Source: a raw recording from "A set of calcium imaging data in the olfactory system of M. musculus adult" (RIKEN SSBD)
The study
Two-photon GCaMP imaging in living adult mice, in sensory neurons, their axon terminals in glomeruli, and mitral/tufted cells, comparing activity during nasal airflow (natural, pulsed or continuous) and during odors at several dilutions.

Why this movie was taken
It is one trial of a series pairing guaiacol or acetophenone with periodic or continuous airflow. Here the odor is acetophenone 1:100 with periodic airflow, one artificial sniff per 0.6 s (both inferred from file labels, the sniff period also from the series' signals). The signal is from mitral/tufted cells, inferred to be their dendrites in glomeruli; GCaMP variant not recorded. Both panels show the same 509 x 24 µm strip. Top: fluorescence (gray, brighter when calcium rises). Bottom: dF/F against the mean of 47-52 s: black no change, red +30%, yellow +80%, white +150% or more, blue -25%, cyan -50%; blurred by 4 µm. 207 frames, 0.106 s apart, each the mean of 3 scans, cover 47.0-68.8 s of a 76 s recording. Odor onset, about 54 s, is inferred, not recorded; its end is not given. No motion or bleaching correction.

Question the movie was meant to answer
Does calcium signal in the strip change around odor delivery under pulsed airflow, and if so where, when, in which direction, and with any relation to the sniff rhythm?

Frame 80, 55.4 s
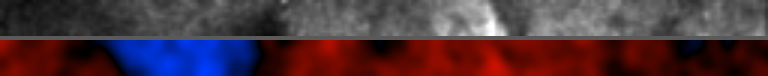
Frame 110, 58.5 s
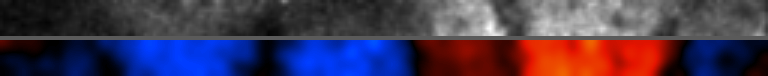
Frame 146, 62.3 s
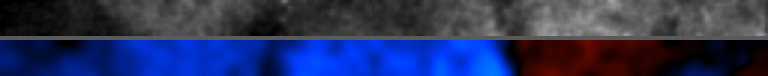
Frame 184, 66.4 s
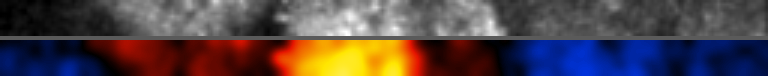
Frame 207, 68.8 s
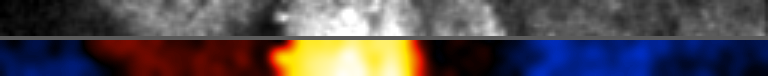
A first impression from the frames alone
The rebounding glomerulus returns shifted by about half a sniff, and its lag stays fixed while its gain grows. Seen: before odor this unit led the brightest territory by about 0.1 s; after the rebound it lags by about 0.2 s. The shift of about 0.3 s is half of the 0.6 s cycle, so it is close to a phase inversion and puts the unit near the timing group across the sharp border. Between 66.3 and 66.4 s it rises from slightly raised to about 80% in one frame, so the late response is steep rather than a smeared tail. Inference: a simple concentration-latency effect should drift as odorant clears, yet the lag is steady. Alternatives are drive at the end of each air pulse, brief relief of block by each clean pulse, or inhibition early in the sniff that delays a threshold-like burst. Periodicity also allows the lag to be read as a lead of about 0.4 s.

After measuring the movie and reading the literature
Silenced smell unit returns half a sniff shifted
In both of two trials in one mouse brain region, a smell-processing unit silenced by a strong odor came back over three times stronger than at rest, with its bursts moved by half a sniff, and the new timing stayed steady to within about 0.03 seconds while the bursts grew.

The cause cannot be tested here: there is no air-pulse or odor trace, no input imaging, no acetophenone dilution series, and the clip ends while the response is still growing. What follows is one field, one territory of five, two of two acetophenone trials.

In clean pulsed air five territories follow the 0.6 s artificial sniff in two timing groups. The dim neuropil leads its bright neighbor by 0.09 s. Acetophenone makes it burst strongly once, then fall silent for about 7 s. When it returns, from 63.3 s, bursts peak 0.20 s after the neighbor: a shift of 0.295 s, half a cycle. Modulation grows to more than three times its resting value. From 64 s it grows threefold while the fitted lag changes by -0.7 ± 1.8 and -0.1 ± 1.8 ms/s in the two trials. Raw peaks creep up to 30 ms earlier, so the lag is nearly, not perfectly, fixed.

The reader asked for rise timing as the refuting test. Trough, mid-rise and steepest slope all move by 0.3 s, and deconvolution changes nothing. Neighbors keep their phase, so frame averaging, drift or a moving reference cannot explain it. In two of two guaiacol trials the same territory is driven without silence and moves slightly the other way.

My preferred reading (about 45%, inferred) is recovery from over-drive: a highly sensitive unit, adapted or blocked at 1:100, in which each sniff becomes effective only in another part of the cycle. A review describes the onset-then-silence part (PMC8369031). A low-concentration delay fits poorly, because falling odor should lengthen the lag and weaken the response.

Measurements against me: in the other three odor-excited cases peaks move earlier, not later, and around acetophenone onset this unit's bursts come about 0.5 s apart, so the return could be the end of an advance. A windowed fit there disagrees with the peak estimate. Odor-specific phase is also a serious rival: guaiacol and acetophenone timing differ by about 0.35 s in this territory. Early inhibition remains possible.

The record carries no paper. The probable source, Iwata 2017, has odor-dependent phase in its title and could not be opened; nor could two papers on odor afterimages and peripheral adaptation. Papers I opened report phase advance with excitation, adaptation-dependent timing and offset transients, but not a sniff-locked return from silence half a cycle shifted. The shift is solid in two trials; its direction and cause are open.

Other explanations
1. Odor-specific phase: acetophenone sets one phase in B and guaiacol another (about 20%). For: about 0.35 s apart in one territory; lag nearly independent of gain. Against: the first acetophenone burst (-0.21 s) is close to the guaiacol one (-0.19 s), though valve timing may set that first burst.
2. Progressive phase advance under strong excitation, so +0.20 s is really a 0.40 s lead (about 15%). For: onset intervals and the advances in A, B (guaiacol) and D; mitral cells advance with drive (PMC7378796). Against: during recovery gain grows about threefold with almost no further advance (at most about 30 ms); a 0.3 s advance from rest exceeds the other cases.
3. Low residual odor with long latency (about 10%). For: late rise is about 0.3 s after B's usual rise. Against: falling odor should lengthen the lag and shrink the response; lag is flat or slightly shorter and amplitude grows.
4. Inhibition early in the sniff, or rebound from it, without receptor block (about 8%). For: A is suppressed in acetophenone, delayed 0.03-0.04 s. Against: A, beside B, returns at its old phase.
5. Artefact or a second overlapping dendrite set (about 2%). Against: rise timing, deconvolution, stable A and C, replicate trial, sharp borders, drift at most 0.8 display pixel, under 1% saturation. The moderate pre/late profile match (r=0.78) leaves a different cell class within B possible.

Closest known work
Nearest opened: PMC8369031, a review: sensitive sensory neurons signal the onset of repeated strong pulses and fall silent, with adaptation lasting seconds. Same: onset burst, then silence. Left as new: the sniff-locked return at a half-cycle shifted phase with growing gain and nearly steady lag, not described in the parts read.
- PMC7378796 (opened): mitral spikes advance with excitation (269 to 207 ms). Same: odor shifts sniff phase. Different: smaller, graded, during odor.
- PMC4672005 (opened): M/T timing with dilution and adaptation across sniffs; discussion mentions suppressing and delaying responses. Different: during odor, awake spiking.
- PMC6597857 (opened): post-odor transients attributed to incomplete clearance. Different: no silence or phase inversion.
- PMC3578271 (opened): OFF responses of juxtaglomerular cells; offset transients, not sniff-locked bursts.
- PMC5890244 (opened): M72 output, acetophenone among ligands, first sniff only. B's receptor is not known.
- PMC3610170 (opened): M/T glomerular imaging, habituation by sniff.
- PMC8127944 (opened): M/T tracking of plumes; excludes onset and offset.
- PMC13116878 (opened), PMC7335155 (opened): airflow-driven glomeruli; antagonism; passages read do not report this.
- Iwata 2017 (no PMC id), PMC3761593 (odor afterimage) and PMC6666444 (adaptation at high concentration): not opened; any may contain it.

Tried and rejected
- Indicator decay or build-up: rejected by trough, mid-rise and deconvolved timing.
- Drifting reference: rejected; C and A clocks stable.
- Projection, averaging, excerpting: each frame averages 3 scans (0.106 s), which limits fine timing, but the sniff (1.67 Hz) is well below the 4.7 Hz sampling limit and averaging applies to all territories, so it cannot shift one by 0.3 s. Display gamma was undone; 8-bit contrast can distort amplitude, not move rise timing by half a cycle. The excerpt ends at 68.8 of 76 s, hiding any return to normal. Raw scans were not available.
- Motion, saturation, repeated frames: rejected.
- Any odor or passage of time: rejected by 2 of 2 guaiacol trials.
- Light from C: only in x about 410-430.
- Perfectly fixed lag: not upheld; up to about 30 ms earlier over recovery.
- 'Late state already at the second odor sniff': kept only as a possibility; the windowed fit and short intervals also allow an advance.
- Phase during silence: amplitude 1-2%, not used.

